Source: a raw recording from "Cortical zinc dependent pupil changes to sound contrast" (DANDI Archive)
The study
The authors play background sounds of equal mean level but low or high contrast (narrow or wide spread of sound levels) to awake head-fixed mice, image auditory cortex and film the pupil. They test whether contrast changes pupil diameter and whether this depends on synaptic zinc, using the chelator ZX1, vehicle, and mice lacking the zinc transporter ZnT3.

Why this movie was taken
It is one of many trials, a baseline before any chelator, in a wild-type C57BL/6J female (AA0317, 45 days old). Two-photon imaging of right auditory cortex, 5 frames/s, 0 to 33.8 s. Viral GCaMP6f (CaMKII promoter, mainly excitatory neurons) brightens as calcium rises with firing. Left: fluorescence. Right: change from each pixel's 25th percentile in this clip, not from the pre-sound period; field-wide mottling there can be depth shift. No sound 0-4 s; random chords at high contrast (40-70 dB) 4-14 s, low contrast (50-60 dB) 14-24 s; then no sound. Authors' motion-corrected copy, smoothed over three frames, borders cropped. Eye not shown; scale not recorded; view may be rotated or mirrored.

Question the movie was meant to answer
Does fluorescence in auditory cortex change during the sounds, the contrast switch or the silence, and where?

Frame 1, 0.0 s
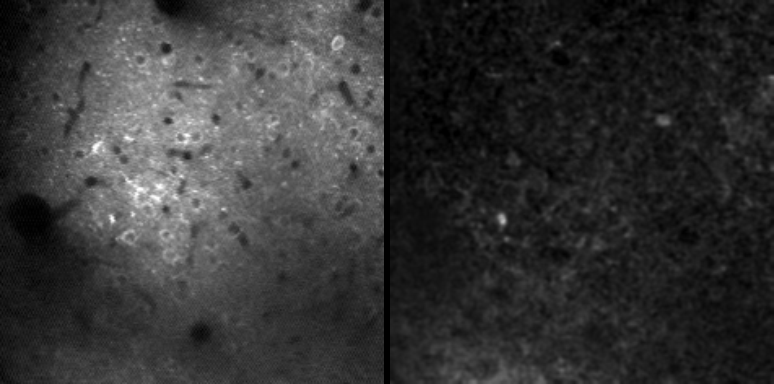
The tissue is a patch of awake auditory cortex in which local excitatory neurons, their neuropil and the vessels that feed them sit in one optical plane. GCaMP6f fills the cytoplasm and is largely kept out of the nucleus, so many somata appear as rings within a glowing mesh of dendrites and axons. Blood carries no indicator, leaving vessels as dark discs and streaks; some small dark discs may instead be unlabelled cells. Expression or optical access is uneven, so brightness at rest does not rank cells by activity.

In auditory cortex generally, sound-driven thalamic and recurrent input makes neurons fire, calcium enters, and GCaMP6f brightens within a fraction of a second and fades more slowly. Neurons also adjust their gain to sound contrast, and zinc loaded into glutamatergic vesicles by ZnT3 helps shape this. Here zinc is intact, and the trial tests how the circuit and arousal, read from the unseen pupil, follow the contrast.

Now, in silence, activity looks sparse. One compact soma near the large vessel stands well above its own low level, and a second, farther across the field, does so weakly, probably from spontaneous firing. Most other somata stay near their low level; the diffuse lift along one edge of the field could be neuropil activity or a depth shift.

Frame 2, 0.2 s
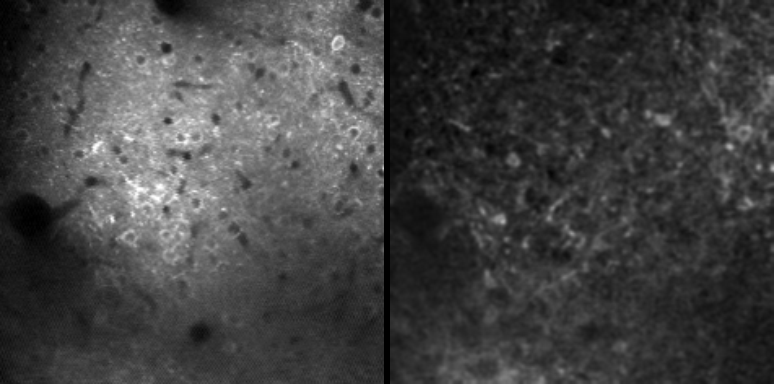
The cortex, still in silence, shows a broad rise within one frame: neuropil lifts from about 3% to 12% above its typical level across much of the field, most strongly along the edge nearest a ring-shaped soma that now stands clear of its surroundings, with several small spots and thread-like processes lifting beside it. A spontaneous burst of shared input is the better reading. In awake cortex such input often recruits neuropil and scattered cells together, so that calcium enters dendrites and axons as well as somata.

A depth shift could also bring fine outlines into view. It should make some structures fade as others appear, yet almost nothing darkens here and the vessels keep their outlines, so movement probably explains only part. The compact soma near the large vessel fades while the second active soma brightens, so the two are not simply rising and falling together. None of this can be a response to sound, because none has been played.

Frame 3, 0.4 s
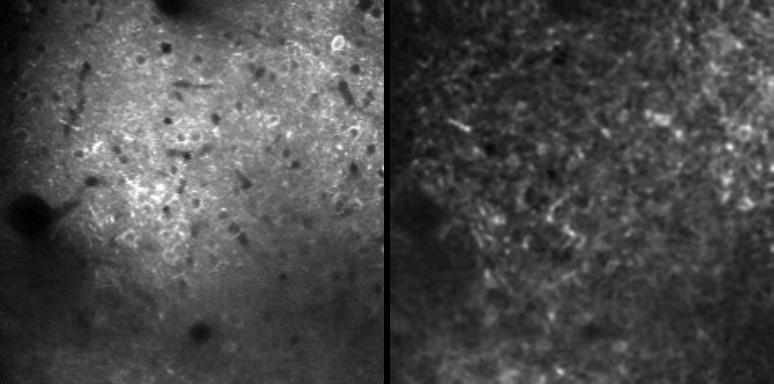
The cortex stays in silence, and the field-wide rise keeps building rather than collapsing after one frame. The typical lift reaches about 18%, and over four-fifths of the tissue stands more than 10% above its usual level. Neuropil brightens most toward the edge with the ring-shaped soma, while many spots and short processes sharpen across the field, including a thread-like segment far from that edge. The second active soma also brightens, together with a small spot beside it, so its calcium may still be climbing.

At the same time, the compact soma near the large vessel keeps fading, and another rounded soma between the two sinks back toward its surroundings. Either could be GCaMP6f decaying after earlier spontaneous firing. The dark vessels do not move or change outline, and no patch of tissue dims as the rest brightens. I therefore favour a shared calcium event, probably synaptic drive to the whole patch, although a small axial shift cannot be excluded. The three-frame smoothing makes either look more gradual.

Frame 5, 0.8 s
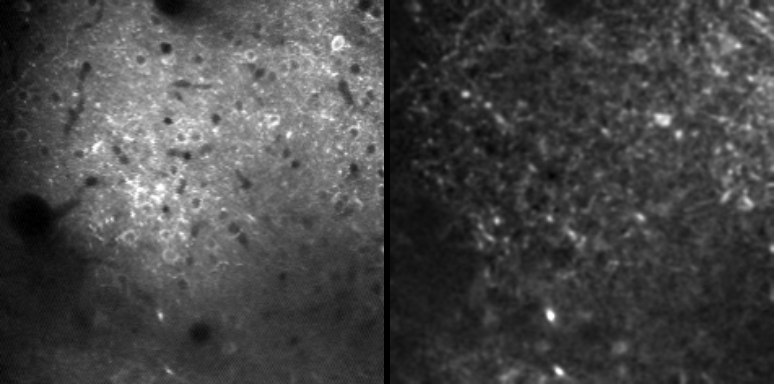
Still in silence, the shared rise stops building in the cortex and a very local change takes over. Two small, compact structures in the dim region near the large round vessel brighten steeply, the nearer one from a faint spot to among the strongest signals in the field within two frames. Both are smaller than the ring-shaped somata, so they are probably dendrites cut across, or swellings on processes. A spontaneous calcium transient would explain the size and isolation of the rise, but a bright process sliding into focus could look the same.

Elsewhere neurites replace one another. The thread-like segment seen earlier disappears while a row of dots appears close by, long fine fibres emerge toward the field edge, and one ring-shaped soma loses its lift. Separate axons and dendrites firing in turn would do this, as would a changing plane, but the vessels give no sign of one. The diffuse rise thins in the dim region, whereas the second active soma keeps climbing and stays compact, making real firing there more plausible.

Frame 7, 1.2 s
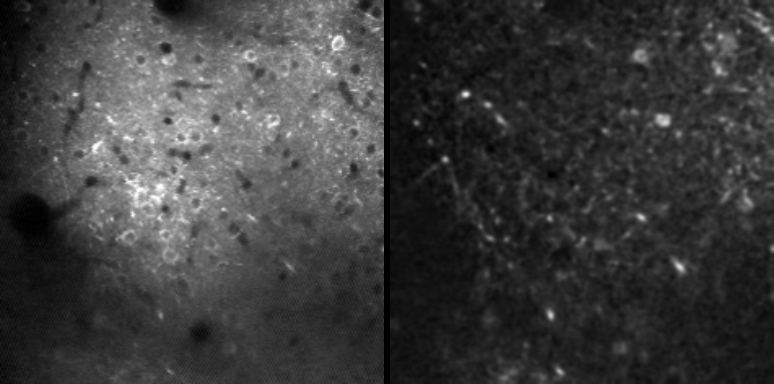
The cortex, still in silence, loses about half of its diffuse lift: neuropil settles across the field, including along the edge where the rise was strongest, while a few discrete structures stay or become bright. The two small structures near the large round vessel dim together over 0.4 s, which GCaMP6f decay after a brief transient could explain, as could their slipping out of focus.

The second active soma holds its signal while the small spot beside it fades, so its calcium probably remains high. Another ring-shaped soma rises gradually, with a darker centre, as expected when calcium climbs in cytoplasm around a nucleus, although better centring in the plane would look alike.

By 1.2 s, a long thin process with a bright spot stands out near the largest vessel, and a short, bright segment appears far from it. Each might be a dendrite or axon carrying a calcium transient. They rise as the shared lift falls, so they are not part of its general brightening; a focus change confined to them remains possible.

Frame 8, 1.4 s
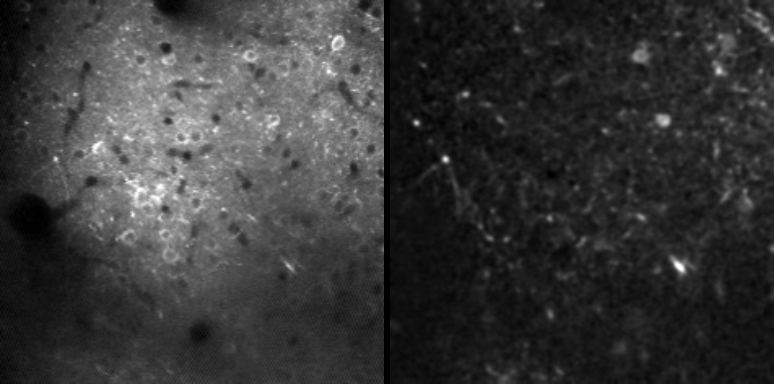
Still in silence, the cortex quietens further, with neuropil settling across the field while one neurite goes the other way. The short segment far from the largest vessel brightens again, becomes the strongest signal in the field, and shows a fainter process diverging from it. It is probably an obliquely cut dendrite, perhaps at a branch point, with calcium still rising. A similarly oriented segment nearby dims over the same interval. This makes a uniform change in brightness unlikely, but a tilting or drifting plane could still reveal one neurite and lose another.

The second active soma barely changes, as expected if its calcium is high and GCaMP6f decays slowly. The long process near the largest vessel and its bright spot also persist, while the two small structures in the dim region keep fading. These diverging courses fit separate calcium events in separate processes better than a single shared depth shift, though they do not establish firing.

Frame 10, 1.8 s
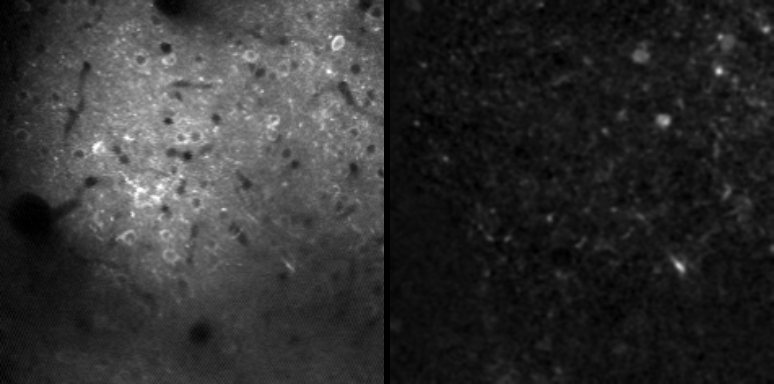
The cortex, still in silence, settles to a sparser state, keeping a few cell bodies raised while most fine processes fall away. The field-wide lift halved between 0.6 and 1.2 s and is nearly gone by 1.8 s, a smooth course that fits GCaMP6f reporting calcium clearance after one shared burst. The long process near the largest vessel and its bright spot fade almost completely within 0.4 s, together with neighbouring spots and the fibres at a distant field edge. Brief transients in thin processes would end this way; a small depth shift could also drop thin structures while sparing thicker somata.

The second active soma and the other ring-shaped soma stay visible, dimming only modestly. The second soma's lift since the start outlasts a brief burst's decay, so it probably keeps firing intermittently. The short bright neurite passes its peak and dims but remains the field's strongest signal, compatible with either decay or drift.

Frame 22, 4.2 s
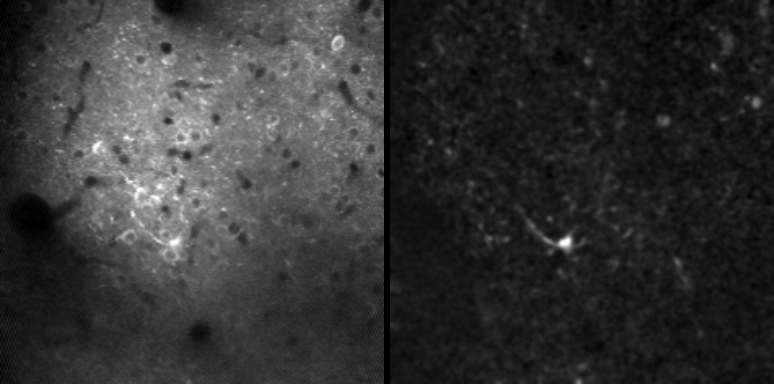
Sound has just begun, and one neuron, or a thick dendrite, brightens strongly while the surrounding cortex stays quiet. A compact body and its curved process, beside the ring-shaped somata in the brightest patch, rise together from a faint lift at 3.8 s to the field's strongest signal at 4.2 s. Their shared timing, with little change in nearby rings, suggests calcium entering one firing cell more than a drifting plane. It is not yet a sound response: the faint lift precedes onset, although three-frame smoothing can spread a later rise backwards, and a spontaneous event could coincide by chance.

In the preceding silence, a long thin neurite far from this cell shone along its length around 2.6-3.0 s, then faded by 3.4 s, as a brief transient or a focus shift would do. The second active soma held its signal until about 3.0 s and then dimmed, suggesting that its firing waned. A compact soma near the field edge peaked just before sound.

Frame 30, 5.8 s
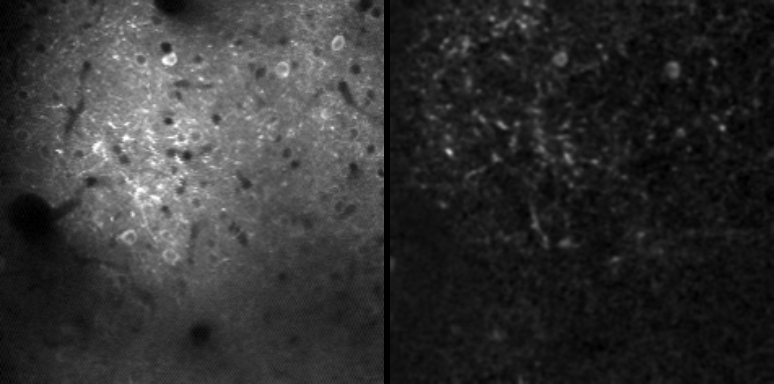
In the first second of the high-contrast chords, neuropil and short neurites brighten, mainly on the largest vessel's side, a plausible shared response to sound onset. The field climbs from 4.0 s to about 6% above its pre-sound level at 4.6 s, by up to 14% on that side but almost nothing at the opposite margin, and half of the rise is gone by 5.8 s. Synaptic drive to one part of the patch fits this uneven spread. Movement also contributes: a dark patch opens by the large vessel's branch around 5.0 s, perhaps because the mouse reacts to the sound. One trial cannot exclude a spontaneous event.

Two ring-shaped neurons then rise in turn. The one farther from the brightest patch emerges by 5.0 s, peaks around 5.2-5.6 s and starts to dim. The one beside a small dark disc is faint at 5.2 s and clear by 5.6 s. Their dark centres suit cytoplasmic calcium, and the staggered order would suit neurons tuned to different chords.

The compact body beside the rings fades steadily, while its process gives way to a steeper one that outlasts it, so the two may not belong to one cell.

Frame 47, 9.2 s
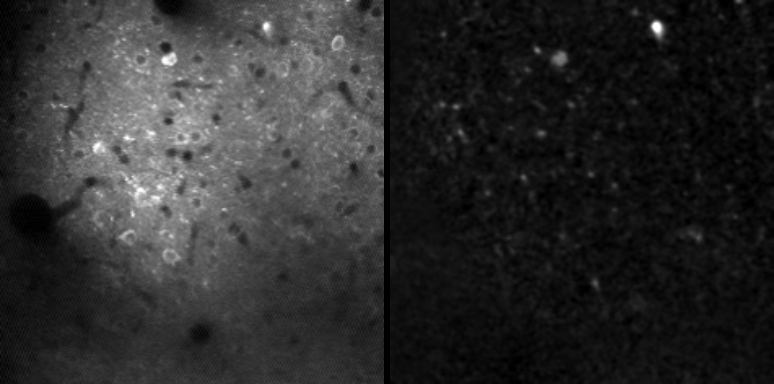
About five seconds into the high-contrast chords, the cortex concentrates its activity in a few neurons while most neuropil falls quiet. A compact body near the field edge, with a short tapering process, is faint by 6.4 s, brightens steeply by 8.0 s and is still the strongest signal at 9.2 s. Its growth over about two seconds suggests repeated firing adding calcium faster than it clears. The soma beside the small dark disc also climbs, its dark centre filling in by 7.0 s. Its lift peaks near 70% at 8.4 s, then falls by about a third by 9.2 s, so its firing has probably slowed.

Fine neurites thin at 7.0 s, return in nearly the same places at 7.6-8.0 s, then give way to a different scatter of spots. Recurring synaptic drive or small axial shifts could do this; the vessel outlines barely change. The farther ring-shaped neuron fades by 7.6 s and does not return with them, so its decline is probably real calcium decay. This strengthens the case for firing in these cells, but one trial cannot tie it to the chords.

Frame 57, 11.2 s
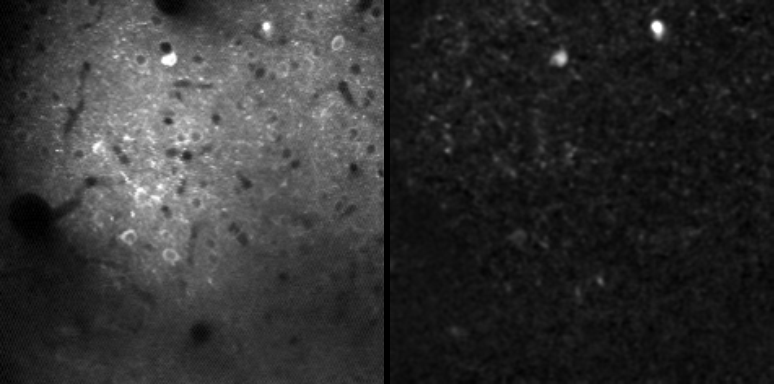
Seven seconds into the high-contrast chords, the cortex still concentrates its activity in two neurons, and both appear to be recruited again. The soma beside the small dark disc keeps dimming until 9.8 s, to about half its earlier lift, then nearly doubles by 10.4 s and stays bright to 11.2 s. Fresh calcium entry from renewed firing would explain this, since nearby structures do not rise with it. The compact body near the field edge stays the strongest signal. It dips slightly around 10.2 s, peaks at 10.6 s with its fluorescence nearly three times its own low level, and eases by 11.2 s. GCaMP6f would have faded substantially after a single burst, so this cell probably fires repeatedly.

Neurites are briefer. An oblique process emerges at 9.6 s, peaks around 9.8-10.2 s and largely fades by 10.6 s, just as a short segment in the dim region peaks. A small forked body elsewhere in that region flickers at 9.6 s. These could be dendritic transients or processes crossing the plane. By 11.2 s, faint fine texture returns to the neuropil, from renewed drive or a small drift. The two somata outlast these changes, but their tie to the chords remains unproven.

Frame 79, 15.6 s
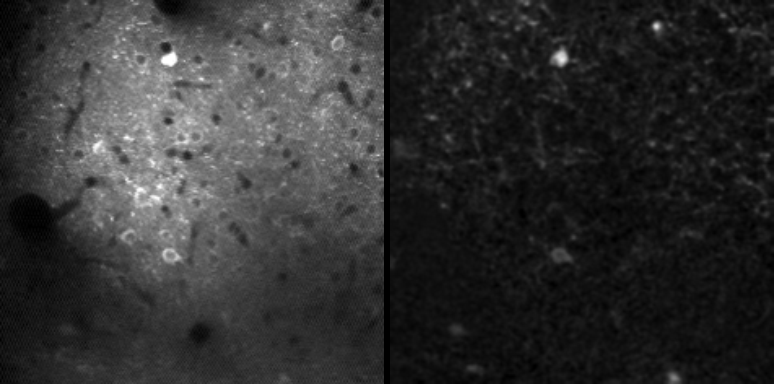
The cortex passes from high- to low-contrast chords at 14 s without an abrupt shared response: the field as a whole changes by only about 1%. The compact body near the field edge has been losing signal since 10.6 s. It falls most steeply over 13.2-14.4 s to about a quarter of its peak lift, recovers partly at 15.0 s and slips again by 15.6 s. Its firing has probably become weak and intermittent, a decline that began before the switch. The soma beside the small dark disc stays bright across the switch, so its calcium remains high under both contrasts.

A ring-shaped soma at the border of the brightest patch lifts by 13.4 s and strengthens to 15.6 s with its centre still dark, as renewed firing or better centring in the plane would explain. Fine neurites also sharpen from 13.4 s and largely persist, by steadier input or a lasting depth shift.

Soft-edged bodies, probably somata slightly out of focus, appear in the dim region around 14.2 s. One at the field edge emerges from about 14.2 s and brightens gradually to 15.6 s. It is the clearest post-switch candidate, but drift could also reveal it.

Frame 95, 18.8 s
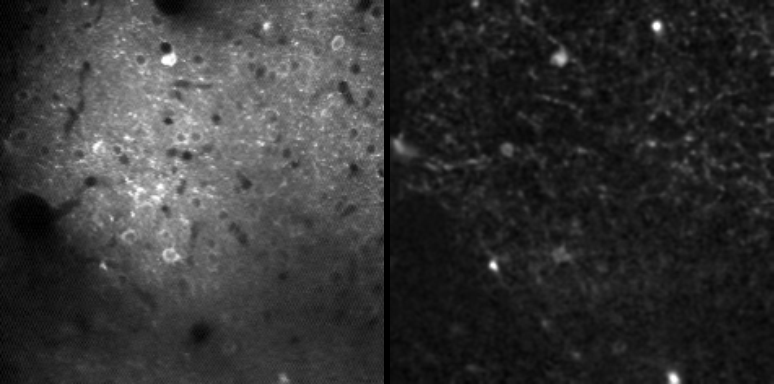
About five seconds into the low-contrast chords, the cortex remains active in a few cells, with no shared jump. The body that appeared at the field edge after the switch keeps brightening, strengthening it as a firing candidate. The compact body that dominated under high contrast is at its weakest near 16.2 s, then more than triples its lift by 16.8 s and stays bright. One neuron has therefore probably resumed firing after a partial pause. The soma beside the small dark disc remains raised, so its calcium stays high.

A rounded soma in the dim region appears at 16.2 s, fades by 16.6 s and is gone by 17.2 s. A brief burst followed by GCaMP6f decay fits, since neighbours barely change. The small forked body of the dim region flickers again at 17.2 s.

Short neurites near the ring-shaped soma take turns: one peaks around 17.8 s, then another emerges at 18.2 s and is bright by 18.8 s. These may be dendritic transients or drift. Near the large vessel, a soft-edged body brightens gradually, joined by fibres and another rounded soma by 18.8 s; drift could reveal all three.

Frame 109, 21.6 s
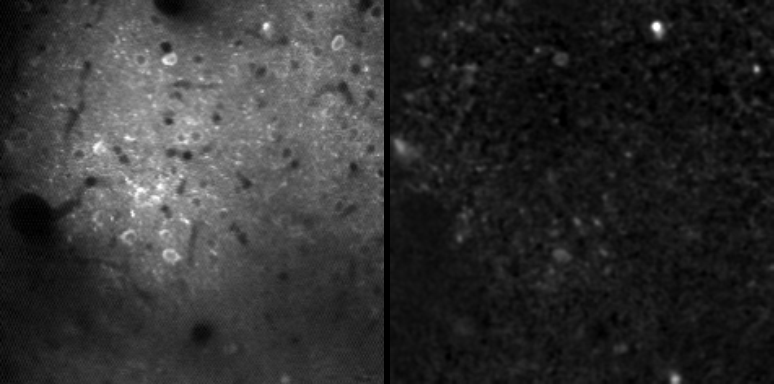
The cortex grows quieter late in the low-contrast chords, as one long-active neuron winds down. The soma beside the small dark disc stays bright to about 20.6 s, then loses two thirds of its lift within a second, until its dark nucleus shows again at 21.6 s. Its firing has probably slowed, letting cytoplasmic calcium clear. That it outlasted the switch by more than six seconds argues against the switch itself stopping it. The body revealed at the field edge after the switch also dims after 20.6 s. The resumed compact body climbs to 20.8 s and eases only slightly, remaining the strongest signal, so the decline is not uniform.

Briefer signals come and go. The small forked body in the dim region is nearly absent at 19.2 s, bright at 19.8-20.2 s and nearly gone by 20.6 s. This is its third brief appearance in the same place during the chords, which fits a neuron or dendrite that bursts repeatedly better than chance refocusing.

Fine fibres persist until about 20.6 s, then thin by 21.6 s, through less synaptic drive or a small drift.

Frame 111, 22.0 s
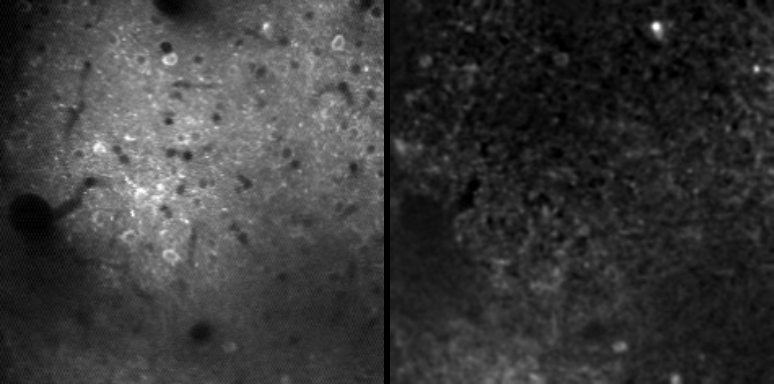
The cortex shifts slightly about eight seconds into the low-contrast chords, and its neuropil brightens at the same time, with no change in sound to prompt either. The tissue jogs sideways at 21.8 s, and a dark patch opens beside the large vessel's branch, as it did after sound onset. It reads best as unlabelled blood moving into the plane, since falling calcium would not carve out a vessel-shaped gap so quickly. Meanwhile the field rises by about 5%, most across the dim region and along one edge, and fine spots in the brightest patch are replaced by different texture. Gains far outnumber losses, so shared synaptic drive probably adds to the movement. The mouse may have stirred.

A ring-shaped soma in the brightest patch loses some of its lift, and the soft-edged body near the large vessel and the post-switch body at the field edge both dim, so with the plane shifting these declines cannot be credited to falling calcium alone. The resumed compact body also eases but stays strongest, so its calcium is probably still high. One rounded soma in the dim region sharpens steadily; firing or refocusing would fit.

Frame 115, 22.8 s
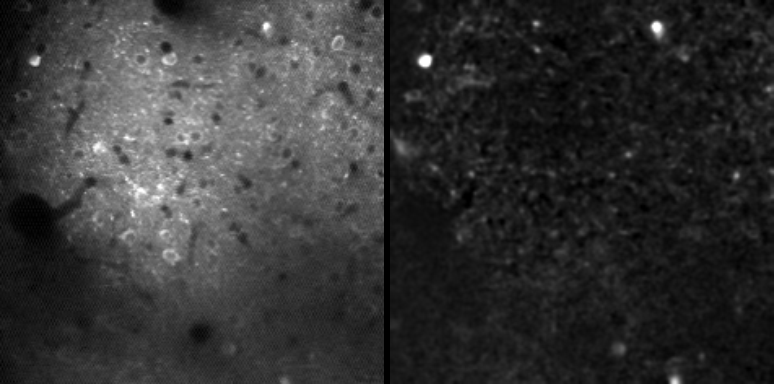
One neuron in the dim margin above the large vessel's side of the field fires strongly late in the low-contrast chords, while the movement-like disturbance around it subsides. Its soma is a faint ring at 22.0 s, climbs steeply through 22.4 s and by 22.8 s is filled and among the strongest signals, with its fluorescence more than three times its low level. A burst of spikes adding calcium for over half a second would produce this, and it keeps rising as the diffuse lift falls, so a shared brightness change cannot explain it. With no sound transition nearby, it could be driven by a particular chord or be spontaneous.

The diffuse lift peaks at 22.2 s, at about 7%, and is mostly gone by 22.8 s. The dark patch by the vessel's branch shrinks only a little over that time, so the plane has not fully returned. The rounded soma in the dim region softens and fades, so its earlier sharpening was probably refocusing. The post-switch body brightens again, by renewed firing or by returning to focus. The resumed compact body also climbs again to a fresh peak at 22.6 s, probably another bout of firing.

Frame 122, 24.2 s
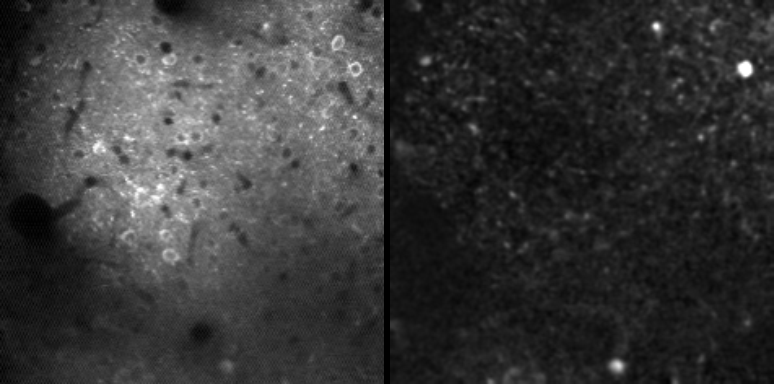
As the low-contrast chords end, one neuron fires hard while long-active cells fall. Beside an oval ring-shaped soma near the field edge, it is a faint ring at 23.8 s, clear at 24.0 s and the strongest signal by 24.2 s. The oval neighbour barely lifts, so firing explains this better than refocusing. Offset responses are common in awake mouse auditory cortex, in 30-70% of responsive neurons (PMC8057817), but the rise straddles the 24 s offset and smoothing blurs its start; a late chord or spontaneous spikes fit too.

The neuron that fired at 22.8 s fades steadily from 23.2 s, as calcium clears after a burst. The resumed compact body, still bright at 23.8 s, loses nearly half its lift by 24.2 s, so its firing probably stops near offset. The post-switch body starts down slightly earlier.

Neuropil lifts by about 4% around offset. The plane also shifts: the dark patch by the vessel's branch lasts to 23.6 s and closes by about 24.0 s as fresh texture spreads. Drift could contribute to the falls and to a rounded body strengthening beside a fading one. The separately recorded pupil averages 121% of its pre-sound size over 22-24 s, against 102% in the two seconds before, so rising arousal may underlie the movement.

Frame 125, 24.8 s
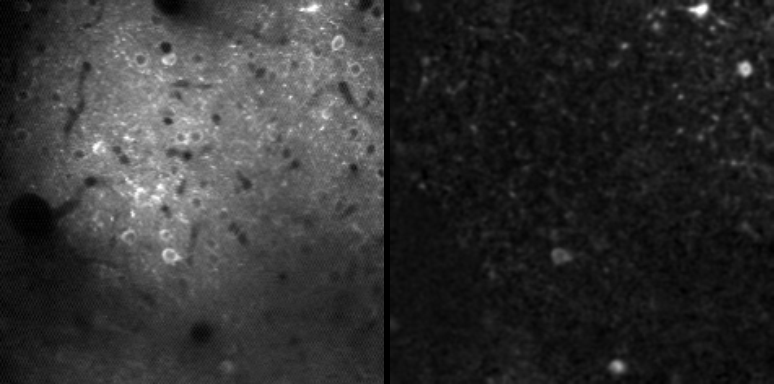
In the first second after sound offset, activity passes from one neuron to another as the brief diffuse lift falls away. The cell that fired around offset holds its peak to 24.4 s, then dims, its dark nucleus showing again by 24.6 s. Its firing has probably slowed or stopped, letting cytoplasmic calcium clear while its oval neighbour stays steady. The compact body that dominated much of the chords keeps falling, from about 115% above rest just before offset to 24% by 24.8 s, the smooth decline expected when a sustained discharge ends.

A body with tapering processes at the field edge is faint at 24.4 s, climbs steeply at 24.6 s and is the strongest signal by 24.8 s. Soma and processes rise together as surrounding neuropil thins, favouring a burst of firing. This rise falls after offset, unlike the earlier cell's, but one trial cannot separate an offset response from spontaneous firing.

A ring-shaped soma at the border of the brightest patch lifts modestly with a small attached spot. Since vessel outlines also sharpen and fine spots change, refocusing could explain that weaker rise. The rounded body in the dim region stays bright as its neighbour disappears.

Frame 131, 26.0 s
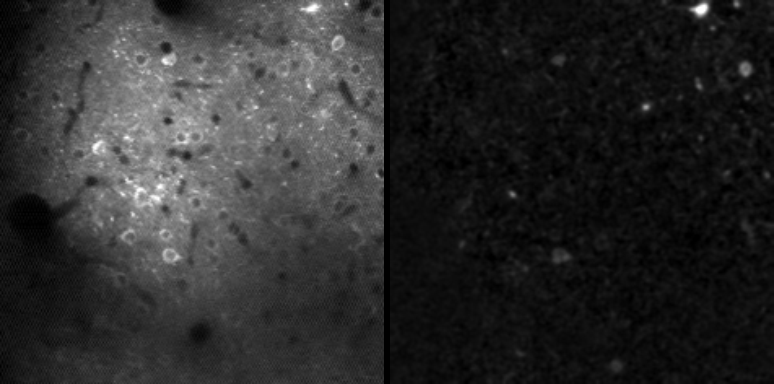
Two seconds into the silence, the cortex settles into sparse activity, with one neuron carrying the strongest signal and no new shared rise. The body with tapering processes at the field edge keeps climbing to about 25.4 s and stays near its peak to 26.0 s as surrounding neuropil thins. GCaMP6f would already be fading after a single burst, so the cell probably keeps firing.

The neuron that fired around offset falls to 25.0 s, recovers slightly at 25.4 s and then dims, as a few further spikes followed by calcium clearance would produce. The compact body that dominated the chords has returned to its resting level. The rounded body in the dim region fades almost completely. Faint rings and vessel outlines newly visible in the fluorescence point to another depth shift, so its loss need not be calcium decay.

Two small structures rise between these cells from about 25.2 s: a paired short segment fades by 26.0 s, while a compact spot persists. Their different courses suit separate dendritic transients, but drift could reveal either. The soma beside the small dark disc lifts again only weakly.

